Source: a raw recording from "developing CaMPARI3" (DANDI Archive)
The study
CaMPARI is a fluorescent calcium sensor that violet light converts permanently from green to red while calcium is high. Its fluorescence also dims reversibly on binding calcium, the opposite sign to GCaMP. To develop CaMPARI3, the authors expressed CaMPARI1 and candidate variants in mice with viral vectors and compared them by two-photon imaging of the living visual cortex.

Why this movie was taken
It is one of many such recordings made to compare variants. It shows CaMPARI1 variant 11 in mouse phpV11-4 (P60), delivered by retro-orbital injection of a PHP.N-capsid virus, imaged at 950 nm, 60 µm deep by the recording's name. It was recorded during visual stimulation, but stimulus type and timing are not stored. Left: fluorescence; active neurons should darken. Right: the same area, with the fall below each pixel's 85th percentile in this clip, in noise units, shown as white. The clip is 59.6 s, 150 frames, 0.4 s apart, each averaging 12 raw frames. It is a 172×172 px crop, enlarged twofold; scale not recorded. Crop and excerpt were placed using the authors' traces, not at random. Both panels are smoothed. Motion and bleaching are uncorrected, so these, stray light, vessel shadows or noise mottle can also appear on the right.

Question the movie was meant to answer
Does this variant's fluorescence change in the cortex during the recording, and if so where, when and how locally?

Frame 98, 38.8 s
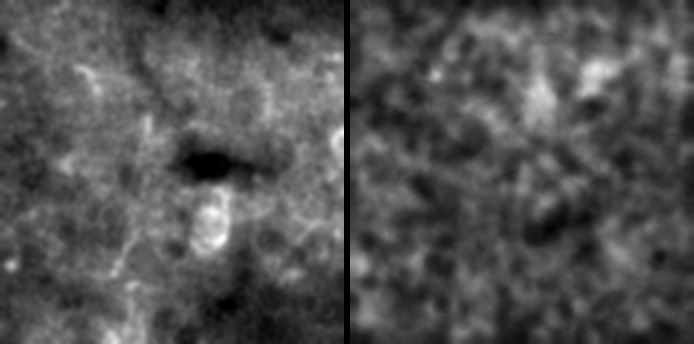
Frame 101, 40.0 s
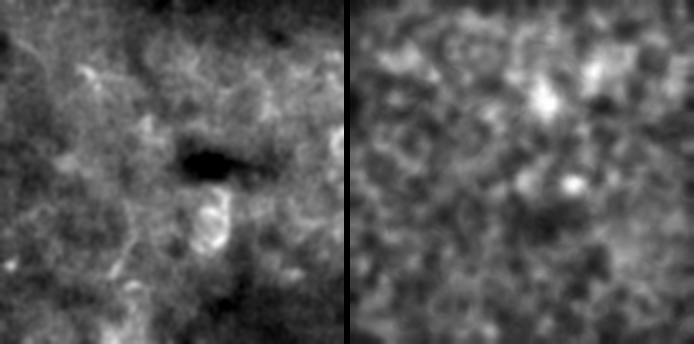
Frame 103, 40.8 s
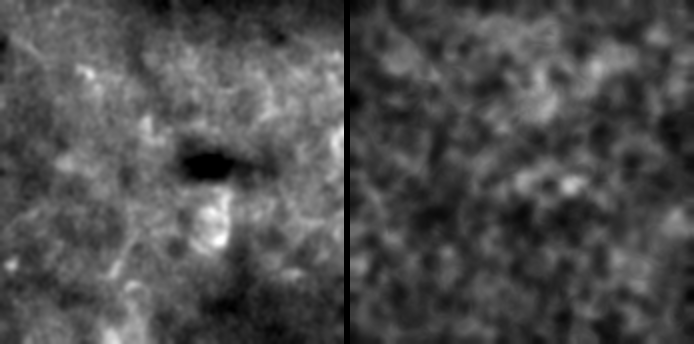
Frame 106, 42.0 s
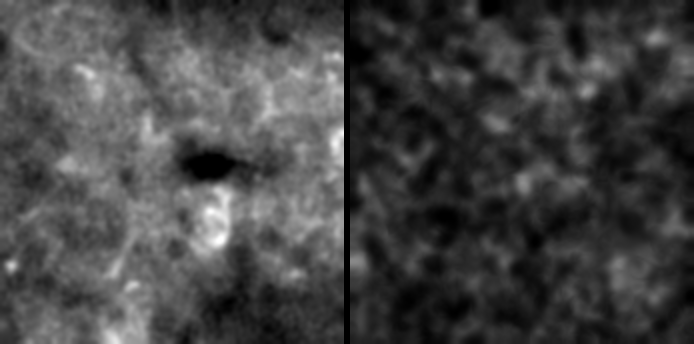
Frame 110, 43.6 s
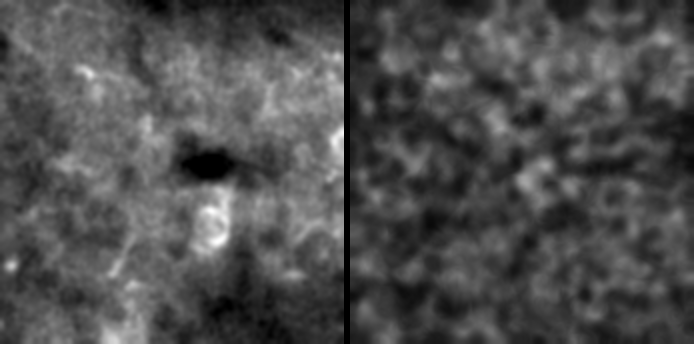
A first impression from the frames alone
One ring-shaped profile, probably a cell body, dims sharply and reversibly. Seen: the ring's rim darkens over about 1.2 s to about 10% below its surroundings (about 13% below its own level two seconds earlier), is darkest at 39.2–39.6 s and is nearly back by 42.0 s with its rim restored. It is the largest local change in the clip, and neighbouring processes keep their place and shape. Known: CaMPARI dims on binding calcium and brightens on release. Inference: a neuron fired a burst. It happens only once in a minute of recording during visual stimulation, so it may be spontaneous, rarely driven or narrowly tuned. A very local depth shift is not excluded.

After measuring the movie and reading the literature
One small spot dims briefly, probably nerve activity
In one recording of a mouse's visual cortex, one small patch dims by roughly a tenth for two to three seconds and recovers, as this calcium sensor should when a nerve cell is active, and four of the six recordings examined, this one included, hold such a dip.

What cannot be tested comes first: there is no calcium-insensitive channel, depth reference, stimulus record or electrophysiology, and only 1,800 of 9,640 frames are here. Cause and cell identity are inferred.

What is seen is one event at one site in one clip. A compact patch loses about 10% relative to its surround between 38.0 and 39.6 s and is back by 41.6 s, with a width of 2.4 s. Defining the patch on its onset and measuring it later gives 6.9%, so the first figure is somewhat inflated by choosing the spot on its own dip. It is the deepest local dip in the clip, but not by a wide margin: -9.1% on a fixed grid, against extremes of 7.2% elsewhere.

The reader's ring needs correcting. The dim centre falls 12% and the rim 8-9%. That fits calcium in a cell body or thick process seen with out-of-focus light. In-plane movement is at most 0.05 px, and shift, blur and scaling explain 4.7% of the change, whereas an injected blur would give 49%. A depth shift confined to the patch remains possible.

The whole field falls by about 3% at the same frames. I first took this as neuropil activity. Against that, top and bottom of the field move together (r 0.98) and the bright cell follows them (r 0.75), as illumination changes would also produce. The field-wide fall is therefore unexplained. It cannot create the local excess.

Smoothing over 0.4 s and 1 px, and averaging 12 raw frames, could widen the event and mute a brief one, but could not make a local dip lasting about eight frames. Excerpting matters more: each clip was placed on its clearest dip, so finding one is expected and says nothing about frequency.

Three of five other movies, all variant 11, contain the same kind of event, 12-16% deep and 2.0-2.8 s wide; one includes an obvious ring cell. Two of two variant-17 clips show none above noise, one borderline. With one mouse and two selected clips, that is no comparison of variants.

A single event does not imply spontaneous or rare firing. Recording length fits a published CaMPARI schedule in which each direction recurs every 64 s, longer than the clip. That schedule is inferred, and no consistent 8 s rhythm was found.

The best reading is a calcium rise in one neuronal profile (about 80%). PMC9871923 already describes fluorescence decreases in V1 neurons with CaMPARI1 and CaMPARI2. What remains is an ordinary example in variant 11.

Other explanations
1. Local depth shift, about 8%. For: no z reference. Against: centre and rim both fall; nearby structure and contrast unchanged; shift+blur+scale R2 0.047 against 0.49 for an injected blur. A pure exchange for a dimmer plane confined to the patch is not excluded.
2. Non-neuronal calcium, about 10% within the calcium reading: promoter not stated; 2.4 s is short for an astrocyte (established knowledge).
3. Haemodynamic shadow, about 5%. For: vessel nearby. Against: compact patch, fast onset and return.
4. Noise plus selection, about 4%. For: excerpt placed on its clearest dip. Against: checks.
5. Laser, illumination or detector fluctuation: cannot make the local 7-10% dip, but is a live explanation of the field-wide fall. Top and bottom of the field correlate at 0.98 and the bright cell follows the field (slope 0.70, r 0.75), falling 1.8% at the event after detrending. My earlier figure of 0.5% for that cell depended on the baseline and does not exclude this.
6. Bleaching: does not reverse.

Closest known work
Nearest: PMC9871923 (opened, passages read). V1 neurons under grating stimulation at 950 nm; some show fluorescence decreases with CaMPARI1 and CaMPARI2. Same: sensor family, area, wavelength, sign, single-cell dips. Differs: local virus injection, parent sensors, known stimulus times. Left as new: only that variant 11 after systemic delivery does the same.
PMC6202339 (opened, passages read): CaMPARI2 in V1, 950 nm, 30 Hz, 512x512 px over 200x200 um, responses to gratings in 8 directions.
PMC10570384 (opened, passages read): CaMPARI2 with a PHP.N virus injected into cortex; photoconversion maps.
PMC10213453 (opened, passages read): retro-orbital PHP.eB GCaMP7s, V1 responses; positive sensor.
PMC5519560 (opening only): coherent visually driven neuropil activity in V1.
The original CaMPARI1 paper (Fosque 2015) was not found; known here only as cited in PMC9871923.

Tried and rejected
Neuropil origin of the field-wide fall, which I favoured on the bright cell's 0.5%: withdrawn after a check. Stimulus locking: 8 s ranks 2 of 48 periods here but 39, 26, 15, 1 and 16 in the others. Alignment of this event (42.9 s of recording time) with that of the same mouse's deeper plane (42.3 s): field signals correlate only 0.19 at zero lag; treated as coincidence. Second spot (112,131), 0.912 at frame 99: z -5.8, -7.2% on the fixed circle, within noise extremes. Vessel as laser reference: clipped at the display floor. In-plane motion and blur: rejected.

